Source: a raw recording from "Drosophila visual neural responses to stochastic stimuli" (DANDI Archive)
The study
The authors manipulate single neuron types in the fly's motion-detection circuit, for example by changing ion channel expression, and ask how the timing of excitatory and inhibitory inputs relates to the speed tuning of direction-selective T4 (light-edge) and T5 (dark-edge) cells. T4 is excited by Mi1 and Tm3 and inhibited by Mi4 and CT1.

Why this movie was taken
It is one of many recordings across genotypes, not chosen for what it shows. This female fly carries RNAi against the calcium channel cacophony in Mi4. T4 and T5 in the optic lobe of the living fly express GCaMP6f (brighter when calcium rises), imaged by two-photon at 930 nm. Left: fluorescence. Right: dF/F against each pixel's 25th percentile in this clip, -30.4% (black) to +295.3% (white). The clip covers 0 to 59.69 s, the first 780 of 12762 raw frames, 4 averaged per frame (about 0.31 s, assuming 13 Hz). Visual stimuli were used in the session, but what was shown here is not stored. Scale and orientation are unknown. Stored frames appear motion-corrected, which can leave black margins and jumps; stripes or uniform flicker are probably stray stimulus light. Bleaching is uncorrected.

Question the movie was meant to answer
How does calcium in T4 and T5 behave during a visual-stimulus session when Mi4 is manipulated?

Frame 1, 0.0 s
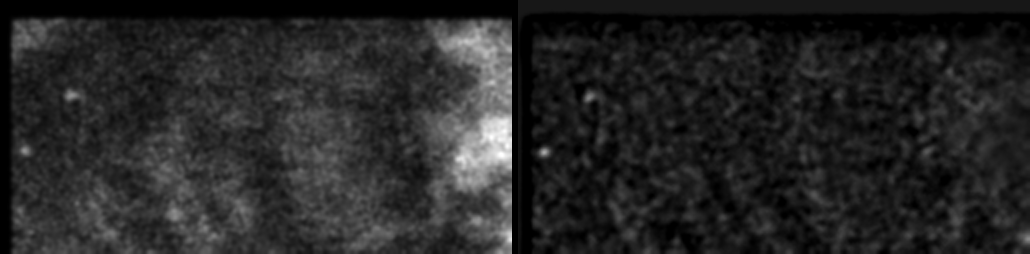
T4 and T5 are the fly's first strongly direction-selective neurons on the light-edge and dark-edge pathways, and here their calcium is mostly near its resting level. T4 dendrites in the medulla receive excitation from Mi1 and Tm3 and inhibition from Mi4 and CT1, inputs offset in space and time, so motion one way sums excitation before inhibition arrives. T5 does the equivalent for dark edges in the lobula, and both send axons to the four direction-tuned layers of the lobula plate. In this fly, knocking down cacophony, the presynaptic calcium channel, should weaken transmitter release from Mi4 and so remove part of T4's delayed inhibition; T5 does not depend on Mi4 in the same way.

GCaMP6f fills a broad, dim, faintly banded stretch of neuropil and a much brighter mass along one edge. That mass barely registers in dF/F, so its brightness probably reflects dense processes or strong expression rather than activity. Only two small puncta on the opposite side stand above baseline, perhaps single terminals or neurites with raised calcium, though one frame cannot exclude noise or slight movement. No layer or column is responding together, and the labelling alone cannot separate T4 from T5.

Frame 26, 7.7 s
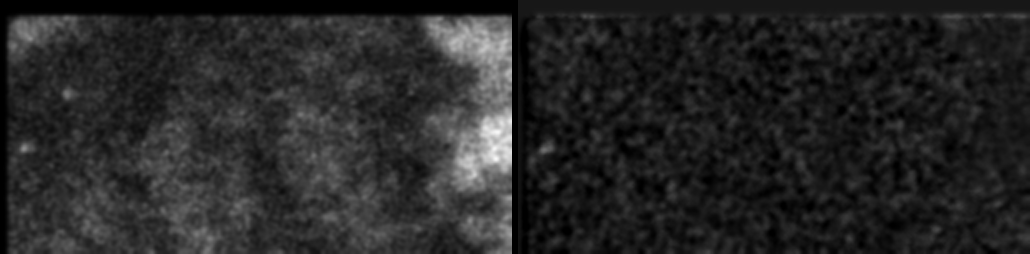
T4 and T5 stay near resting calcium throughout these eight seconds, with no layer, column or patch of neuropil rising together above the pixel noise. Weakening Mi4 release would not necessarily raise T4 calcium by itself. Inhibition mainly shapes a response once Mi1 and Tm3 are driving the cell, and CT1 should still be inhibiting it, so a partial loss could stay hidden without effective light-edge motion. The stimulus here is unknown and there is no control fly, so this quiet cannot be read as either an effect or a lack of effect of the knockdown.

Of the two puncta, one drops to baseline in dF/F within about a second but remains dimly visible in GCaMP6f, so it is a lasting structure, probably a neurite or terminal. The other stays weakly elevated and varies without a clear calcium-like rise and decay. Because the tissue shifts slightly over the same period, movement or focus could explain both, which weakens my earlier suggestion of raised calcium.

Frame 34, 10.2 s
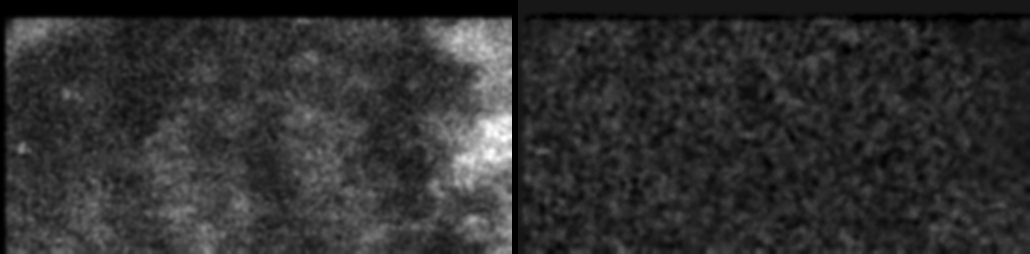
T4 and T5 do not respond locally yet, although the visual display has probably begun to brighten. From about 8.6 s the whole field rises smoothly, from near 1% to about 18% in median dF/F by 10.2 s. The added signal is of similar size in dim and bright tissue, which fits stray stimulus light reaching the detector rather than calcium, since T4 or T5 activity should follow columns and layers. No layer or column separates from this uniform rise. If the light does report the display, the fly is seeing a light increment, the kind of change that drives Mi1 and Tm3 and through them T4, but the effective part of it has not reached the receptive fields in this plane.

The remaining elevated punctum fades in dF/F after 8.3 s but reappears at 9.5 s, slightly displaced, while its GCaMP6f spot persists throughout. Its changes coincide with shifts of the tissue, so movement off and onto its baseline position explains them better than falling calcium. With no local response yet, Mi4's contribution is untested.

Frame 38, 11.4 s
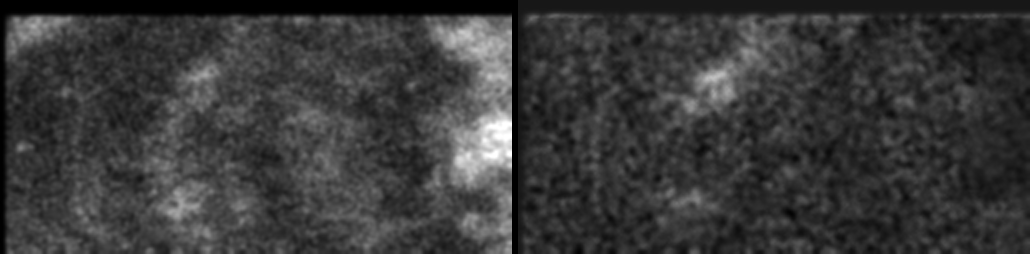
A local group of T4 and/or T5 processes is now activated, the first convincing calcium response in this clip, and it comes while the stimulus light is still rising. A small patch at the upper limit of the imaged neuropil rises at 10.8 s, with a weaker one at the same border nearer the bright mass, and it weakens by 11.1 s. By 11.4 s an oblique strip deeper in the tissue has risen within one averaged frame, along with a weaker, separate patch farther along the neuropil. GCaMP6f itself brightens at these sites while the lasting puncta stay in place, so tissue movement is an unlikely cause.

The rest of the neuropil shows only the uniform, probably stray-light rise, now about 32% in dF/F, as expected if few columns or one direction-tuned layer are driven. The sequence is probably a light edge crossing neighbouring receptive fields, since these neuropils map visual space. T4 responds to moving brightness increments and T5 to decrements (PMC5582866), so the timing favours T4, though the display itself is not recorded. Depolarisation opening voltage-gated calcium channels is the likely source. Without a control fly, the response cannot be credited to weakened Mi4 inhibition.

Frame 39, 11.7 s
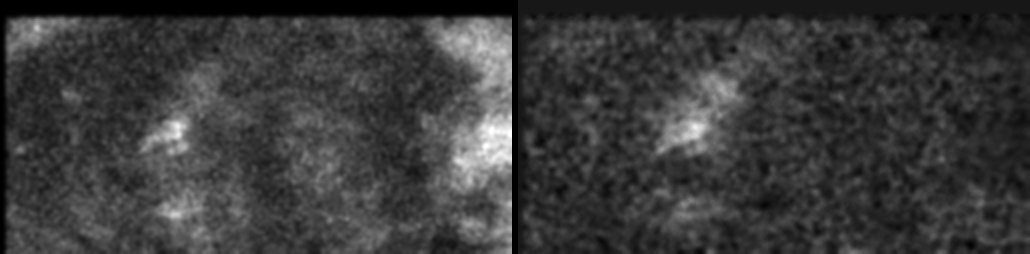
Calcium activation has moved on to the next stretch of T4 and/or T5 processes in the same oblique band. The part that led 0.3 s ago is dimmer but still above baseline, while the processes next to it, farther from the first patch, now carry the strongest dF/F, with matching new brightness in GCaMP6f. With the patch at 10.8 s, this makes three sites rising in order along one line, which strengthens the idea of a stimulus edge crossing neighbouring receptive fields. Electrical spread within one neuron would take milliseconds, so successive columns are the likelier source.

The lingering signal behind the front probably combines GCaMP6f's slow decay with remaining calcium, so it cannot be read as prolonged excitation from weakened Mi4 inhibition. The separate, weaker patch ahead stays modestly active. It rose before the front arrived, so a single sweeping edge may not explain everything; a second stimulus feature or differently tuned cells could.

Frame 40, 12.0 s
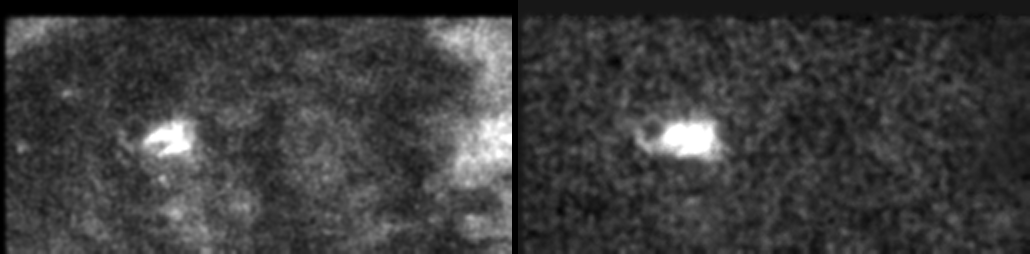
A small cluster of T4 and/or T5 processes now responds far more strongly than anything before, while its neighbours fall back towards rest. The processes that led at 11.7 s have risen to the top of the dF/F scale, so calcium there is at least about fourfold in GCaMP6f terms and its true peak is hidden. A thin, curved neurite joins the cluster on its far side. GCaMP6f brightens in the same place and the lasting puncta hold position, so this is activity rather than movement.

The front has moved on only a short way while gaining strength, and the separate patch ahead has dimmed but is still above the uniform stray-light level. A single sweeping edge therefore remains possible: the edge would be driving these columns well as their inputs sum, with some cells ahead already weakly active. The rest of the band dropped within one averaged frame, so its response was brief. Strong drive alone could produce this peak; it does not show lost Mi4 inhibition.

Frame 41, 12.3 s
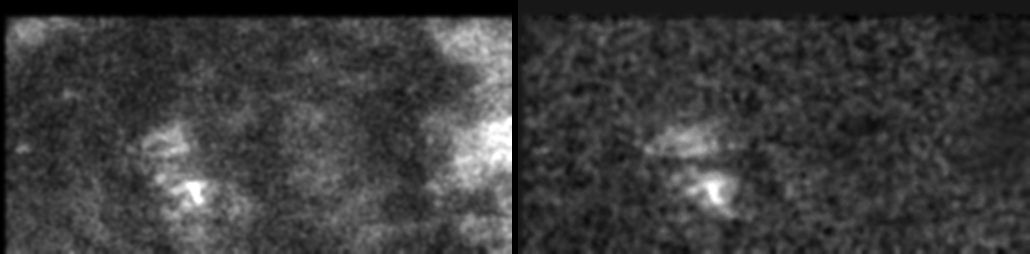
Activation has advanced to the next group of T4 and/or T5 processes, while the strongly driven cluster is already recovering. The new group lies beyond that cluster, farther from where the sequence began, beside and partly overlapping the patch that had been weakly active since 11.4 s. It holds a compact, branched core near the top of the dF/F scale, with GCaMP6f brightening to match. This continued advance in one direction supports a moving stimulus over unrelated local features; some cells ahead of the front were already weakly driven, and its arrival drives that region strongly. The strip between the groups is weaker but clearly raised, so neighbouring columns along the band may be recruited continuously, with the two groups as the best-driven ones.

The earlier cluster has fallen from saturation to a moderate, patchy residue within one averaged frame, about as fast as GCaMP6f usually reports falling calcium. Calcium entry there must therefore have largely ended. Such a brief response gives no sign of prolonged excitation, but it cannot test the Mi4 knockdown without a control.

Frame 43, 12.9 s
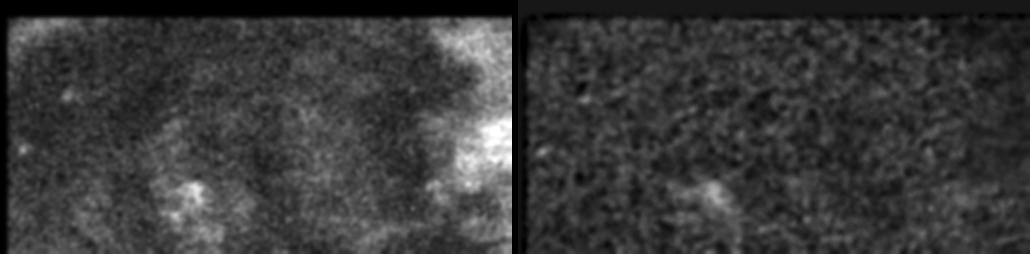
The second group of T4 and/or T5 processes peaks and then shuts off, repeating the first cluster's response about 0.6 s later. At 12.6 s it exceeds the top of the dF/F scale as a continuous hooked shape with a thin side arm, probably the branches of one or a few neurons. By 12.9 s only a moderate residue remains, so calcium entry has largely stopped and clearance dominates. The first cluster still holds a weak residue at 12.6 s and is almost at rest by 12.9 s. These matching, staggered time courses favour one stimulus passing successive receptive fields over two unrelated features.

At 12.6 and 12.9 s a weaker patch also rises beside the lower part of the bright mass, too small and isolated to place in the sequence. The stray stimulus light stops rising at about this time, so the brightening edge may have finished its passage or left these receptive fields. The lasting puncta reappear faintly in dF/F as the tissue shifts, which supports movement as their cause. The rapid recovery shows no prolonged calcium, but cannot reveal whether Mi4 inhibition was weakened.

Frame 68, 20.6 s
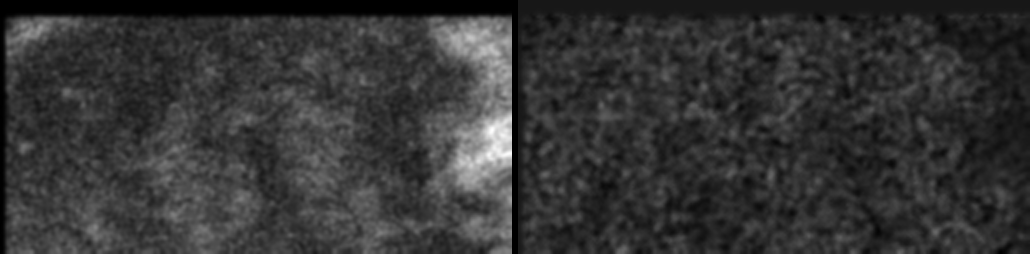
T4 and T5 return to rest and stay there under steady light. The last active group loses its remaining response by 14.2 s, within about 1.3 s, while the whole field remains evenly about 30% above its level before 9 s. That lasting offset has nearly the same absolute size in dim and bright tissue, so it is probably stray light from a display that has stayed bright, not lingering calcium. At the responding sites calcium itself was cleared by pumps and buffers, with no plateau or after-response.

From 13 to about 20 s the light level hardly changes and no layer or column stands out from it. The silence fits cells driven by moving edges rather than by steady luminance. Mi4, in contrast, responds to light steps without much decay in other work (PMC7069908), so a bright screen could keep residual Mi4 inhibition active, but nothing here measures it. With no excitatory drive, neither weakened Mi4 release nor remaining CT1 inhibition would be visible.

The lasting puncta sharpen and blur without any neuropil response, which further favours movement or focus. Faint curved outlines at 20.6 s are too weak to call activity.

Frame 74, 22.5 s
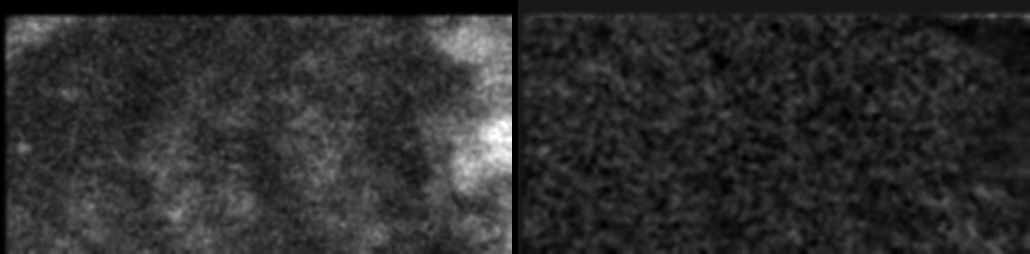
T4 and T5 in this plane stay silent while the visual display probably darkens. Between 20.9 and 22.5 s the whole field falls from about 27% to 13% in median dF/F, by an almost equal amount in dim and bright tissue, so this is most likely declining stray stimulus light rather than focus, or many neurons lowering their calcium together. A falling light level is the kind of change that T5, the dark-edge cell, can report if it moves in the preferred direction, yet no column or layer rises. Sampling is continuous, so a response as strong as those at 12 s in this plane would have been seen.

The dark edge may not have reached the receptive fields imaged here, may be moving the wrong way, or may drive cells outside the plane. Because T5 does not receive the same Mi4 input as T4, this silence would not be expected to reveal the knockdown.

The faint curved outlines at 20.6 s are gone by 20.9 s without matching GCaMP6f change, so they were noise or slight movement. A weak patch beside the bright mass at 22.5 s is probably movement too.

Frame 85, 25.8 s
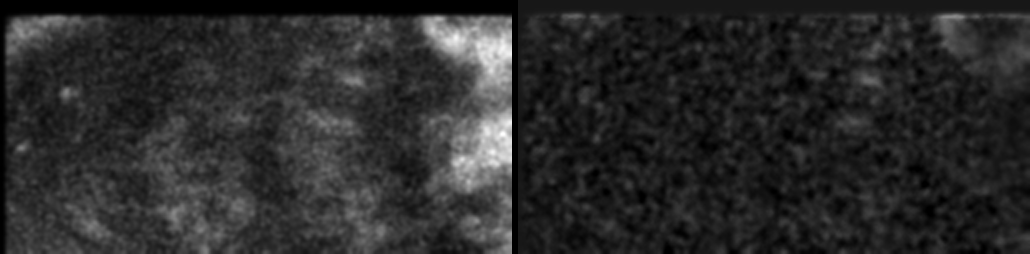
T4 and T5 give no sweeping response over these three seconds as the stray stimulus light reaches its low level at about 25 s, but a few structures brighten. Two short processes in the neuropil between its centre and the bright mass rise by 25.8 s, with matching GCaMP6f streaks. The one nearer the neuropil's upper limit appears briefly at 23.7 s, then is about 40 to 50% above its resting level from 24.9 s. Over the same period the neighbouring lobe of the bright mass rises broadly, most along its border.

The timing allows a weak T5 response to the darkening, since T5 signals moving dark edges. However, the processes brighten slowly and together with the mass instead of in succession, and the lasting puncta on the opposite side sharpen too. A slight focal shift or tilt bringing these structures into the plane is therefore at least as likely, and the border-weighted rise fits it. Nothing here matches the abrupt, strong activation near 12 s, so this drift should not be read as T4 disinhibition from weakened Mi4 release.

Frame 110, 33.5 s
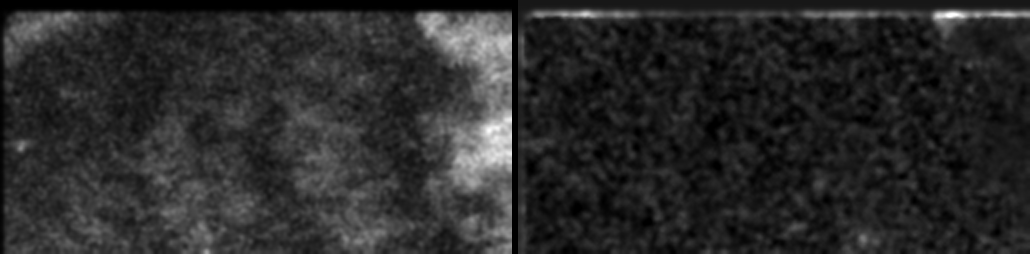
Some T4 and/or T5 processes may have had a weak calcium rise between about 25 and 28.5 s, during the dark phase of the stray stimulus light, then returned to rest. The short neurites near the bright mass, two at 25.8 s, become a loose group of streaks by 27.1 s, about 50% above rest at the clearest site, with others deep in the neuropil. A small patch nearer the neuropil's centre starts to rise at about 26.8 s, peaks at 28.0 s as most streaks fade, and is gone by 29.5 s. Several depths are raised together, without the ordered advance seen near 12 s.

The upper lobe of the bright mass rises with the streaks to about 45% near 27.7 s, then subsides over more than five seconds, far slower than any earlier response. The lower lobe does not follow. A weak T5 response to darkening could explain the streaks, and a local tilt of the tissue could explain both streaks and lobe; I cannot separate them.

From 28.3 s the tissue sits displaced, giving a false dF/F rim along its border. A thin neurite seen from 29.2 to 31.1 s probably drifted into focus. The spot deep in the neuropil at 33.5 s, as the light starts to rise again, is too brief to judge.

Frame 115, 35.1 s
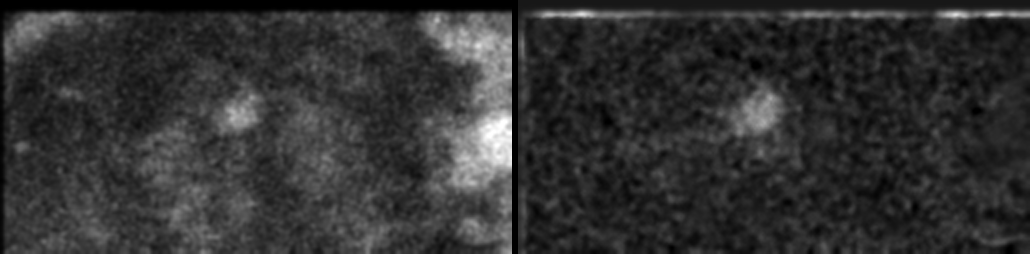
T4 and/or T5 processes are active again as the stray stimulus light rises for the second time, in a sequence running from deep in the neuropil towards its upper limit, roughly opposite to the order near 12 s. The deep spot at 33.5 s, which I called too brief to judge, was the onset of a real response: it grows into a short, branched process by 34.2 s and has lost about half its strength by 34.5 s. In the neighbouring stretch of neuropil, weak activity at 34.2 s advances at 34.5 and 34.8 s, then becomes a compact, strong patch by 35.1 s, with the trailing part already dimmer. GCaMP6f brightens at these sites, so this is calcium rather than movement.

The even brightening of the field, about 14% by 35.1 s, suggests that another light edge is crossing successive receptive fields, now probably in the opposite direction. That favours T4 of a different direction preference, though the layers cannot be identified. The patch remains below the top of the dF/F scale. Calcium falls behind the front within a frame or two, which shows no prolonged excitation, but cannot isolate Mi4's effect.

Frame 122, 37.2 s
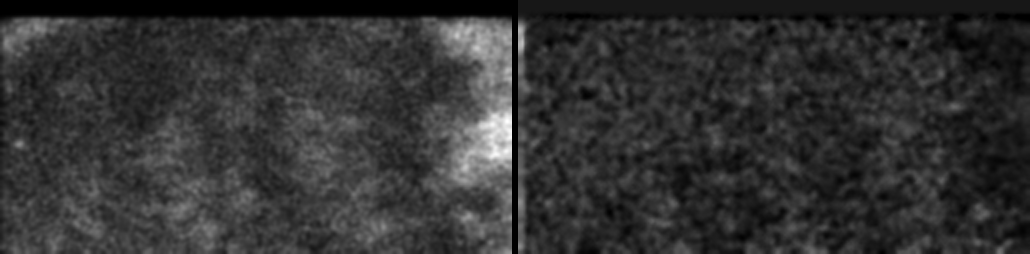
T4 and/or T5 processes complete the sequence and return to rest. At 35.4 s the compact patch has already dimmed, and activity extends from it along a narrow oblique process towards the neuropil's upper limit. By 35.7 s only that far end is still raised, and by 36.3 s nothing stands above the noise. GCaMP6f shows the same shift in position, which supports calcium moving from one set of processes to the next rather than tissue drift.

This continued advance strengthens the idea of a light edge crossing successive receptive fields. The stray stimulus light pauses between 35.4 and 36.6 s and then climbs again to about 23% by 37.2 s, without any new local response. The later brightening therefore probably falls outside the receptive fields in this plane, or does not move in a direction these cells prefer.

A faint, diffuse rise behind the front at 35.4 s is too brief to interpret. Decay within about a second again shows no prolonged calcium, though this cannot isolate Mi4's contribution. The false rim disappears by 36.9 s as the tissue shifts, and the bright mass's lower dF/F probably reflects movement, focus or bleaching.

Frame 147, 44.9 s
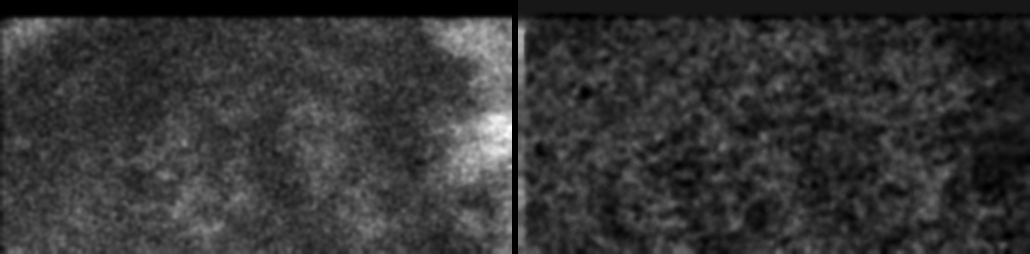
T4 and T5 remain at rest for nearly eight seconds after the second response sequence, with no column, layer or group of neurites rising above the noise. The stray stimulus light climbs a little further to about 27% in median dF/F and then stays almost level, as it did during the earlier silent period. The cells thus again ignore a steadily bright display, as expected of neurons that need a moving edge. The processes active between 33.5 and 35.7 s show no rebound or delayed calcium rise. Without excitatory input from such an edge, any loss of Mi4 inhibition would stay hidden.

The two lasting puncta sharpen in GCaMP6f from about 39.7 to 42.5 s, while the false rim along the tissue border returns, and both have faded by 44.9 s when the rim is gone. At that point the upper punctum's site falls below baseline. This shared timing strengthens the case that the puncta change through movement or focus rather than calcium. The coarser dF/F grain at 44.9 s is likewise not activity.

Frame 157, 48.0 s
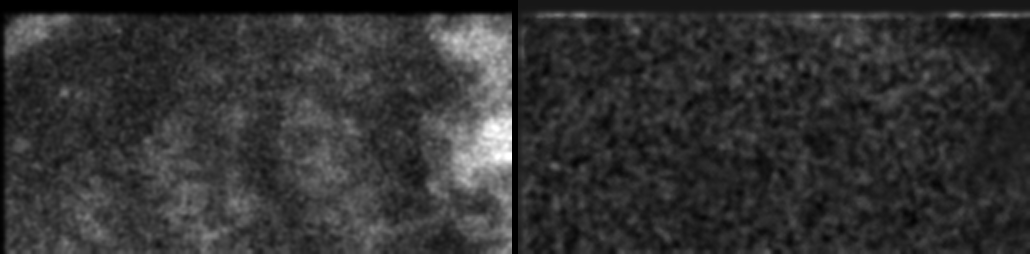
T4 and T5 stay at rest while the stray stimulus light begins to fall, from about 28% in median dF/F at 45.2 s to 21% at 48.0 s. The decline is spread across the field, so it probably reports a darkening display rather than calcium. No column, layer or neurite rises above the noise. In other flies of this dataset with the same light time course, T4 and T5 processes respond between about 46 and 48 s, including two flies with the same Mi4 knockdown. The absence here is therefore more likely a matter of which cells lie in this plane, or where their receptive fields look, than of the manipulation. T5 would be the expected responder, and it does not depend on Mi4 as T4 does.

GCaMP6f in the neuropil and bright mass looks slightly crisper from 45.5 s, and the two lasting puncta reappear without any dF/F rise, so the tissue has most likely moved back into its usual position or focus. By 48.0 s the lower punctum has faded while the false rim strengthens, so puncta and rim do not track each other simply; sideways shift and focus probably vary separately.

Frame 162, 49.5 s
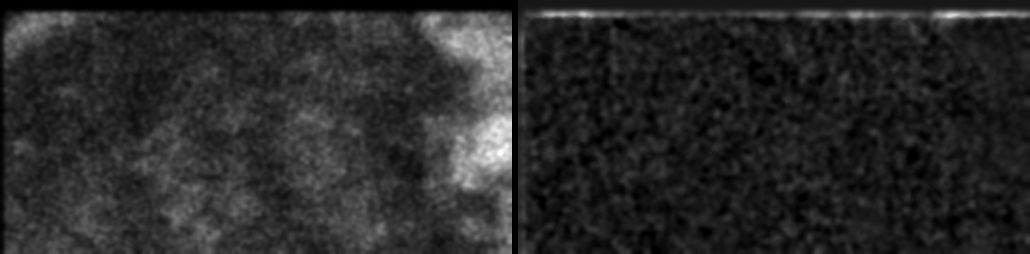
T4 and T5 stay silent through these 1.5 seconds even though the stray stimulus light now falls steeply, from about 21% to 2% in median dF/F. The loss is spread across the whole field and similar in size in dim and brighter tissue, so it is most likely the display going dark. Active inhibition could lower calcium in principle, but not this evenly across layers and columns, and bleaching or focus would not return the field so quickly to its earlier dark level.

Sampling is continuous here, so a response like those near 12 s or 35 s in this plane would have been seen. No column, layer or neurite rises, and a faint oblique streak near the bright mass at 48.0 s is gone by 48.3 s, too weak and brief to count as calcium. The cells imaged here thus responded clearly to brightening but not to this darkening, as T4 would. However, T5 cells may simply lie outside the plane, prefer another direction or have receptive fields that the dark edge missed.

The upper lasting punctum blurs and the false rim strengthens over the same period, which is tissue movement. Mi4's contribution remains untested.

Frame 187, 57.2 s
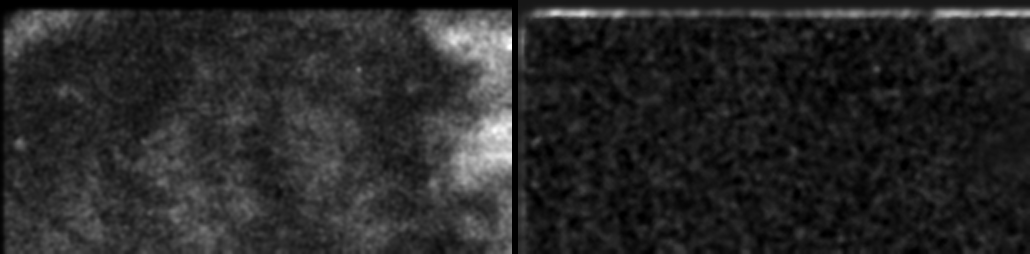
T4 and T5 show no sweeping response during this dark phase of the stray stimulus light, but the upper lobe of the bright mass brightens slowly and a few nearby processes brighten with it. The lobe rises in GCaMP6f from about 50 s, stays about 40% above rest from 51.7 to 53.5 s as two patches, and has largely faded by 57.2 s. Short streaks in the neuropil beside it are raised by about 30 to 40% from 50.8 to 52.6 s, at the site that brightened between 25 and 28 s. The lower lobe shows no comparable rise.

This is the second time that lobe and streaks brighten together around or after darkening. Slow calcium entry into densely packed processes or cell bodies could do this, but the lobe also changes its internal outline, its decline takes seconds, and the streaks do not advance in order. A local tilt or focal shift of the tissue remains at least as likely, perhaps from the fly moving. Short streaks across the deep neuropil at 54.8 s suggest a brief jolt. Such a slow, weak rise is no evidence of T4 disinhibition from weakened Mi4 release.

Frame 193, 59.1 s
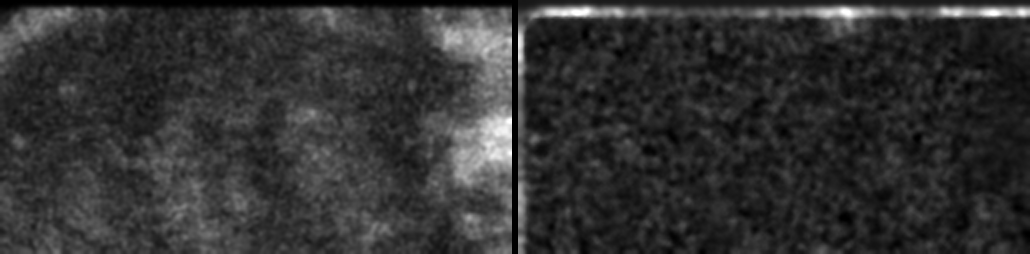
A small group of T4 and/or T5 processes at the neuropil's upper limit is probably activated at 58.5 s, as the stray stimulus light rises for the third time. The patch appears within one averaged frame in both GCaMP6f and dF/F, about twice its resting level after allowing for the general brightening, then persists more weakly to 59.1 s. Both earlier clear sequences also came during such brightening, and the one near 12 s began at this border, so a light edge entering the first receptive fields is the likely cause. That timing favours T4.

The patch abuts the false dF/F rim, part of which strengthens as the tissue shifts, so a bright structure carried in across the border is not excluded. No neighbouring processes have clearly followed after about 0.6 s, so there is no advance across receptive fields yet. A faint rise beside the lower bright mass is probably movement.

Sampling is continuous, so a strong response elsewhere in the plane would have been visible. Without cell identity or a control fly, the patch cannot be linked to weakened Mi4 inhibition.

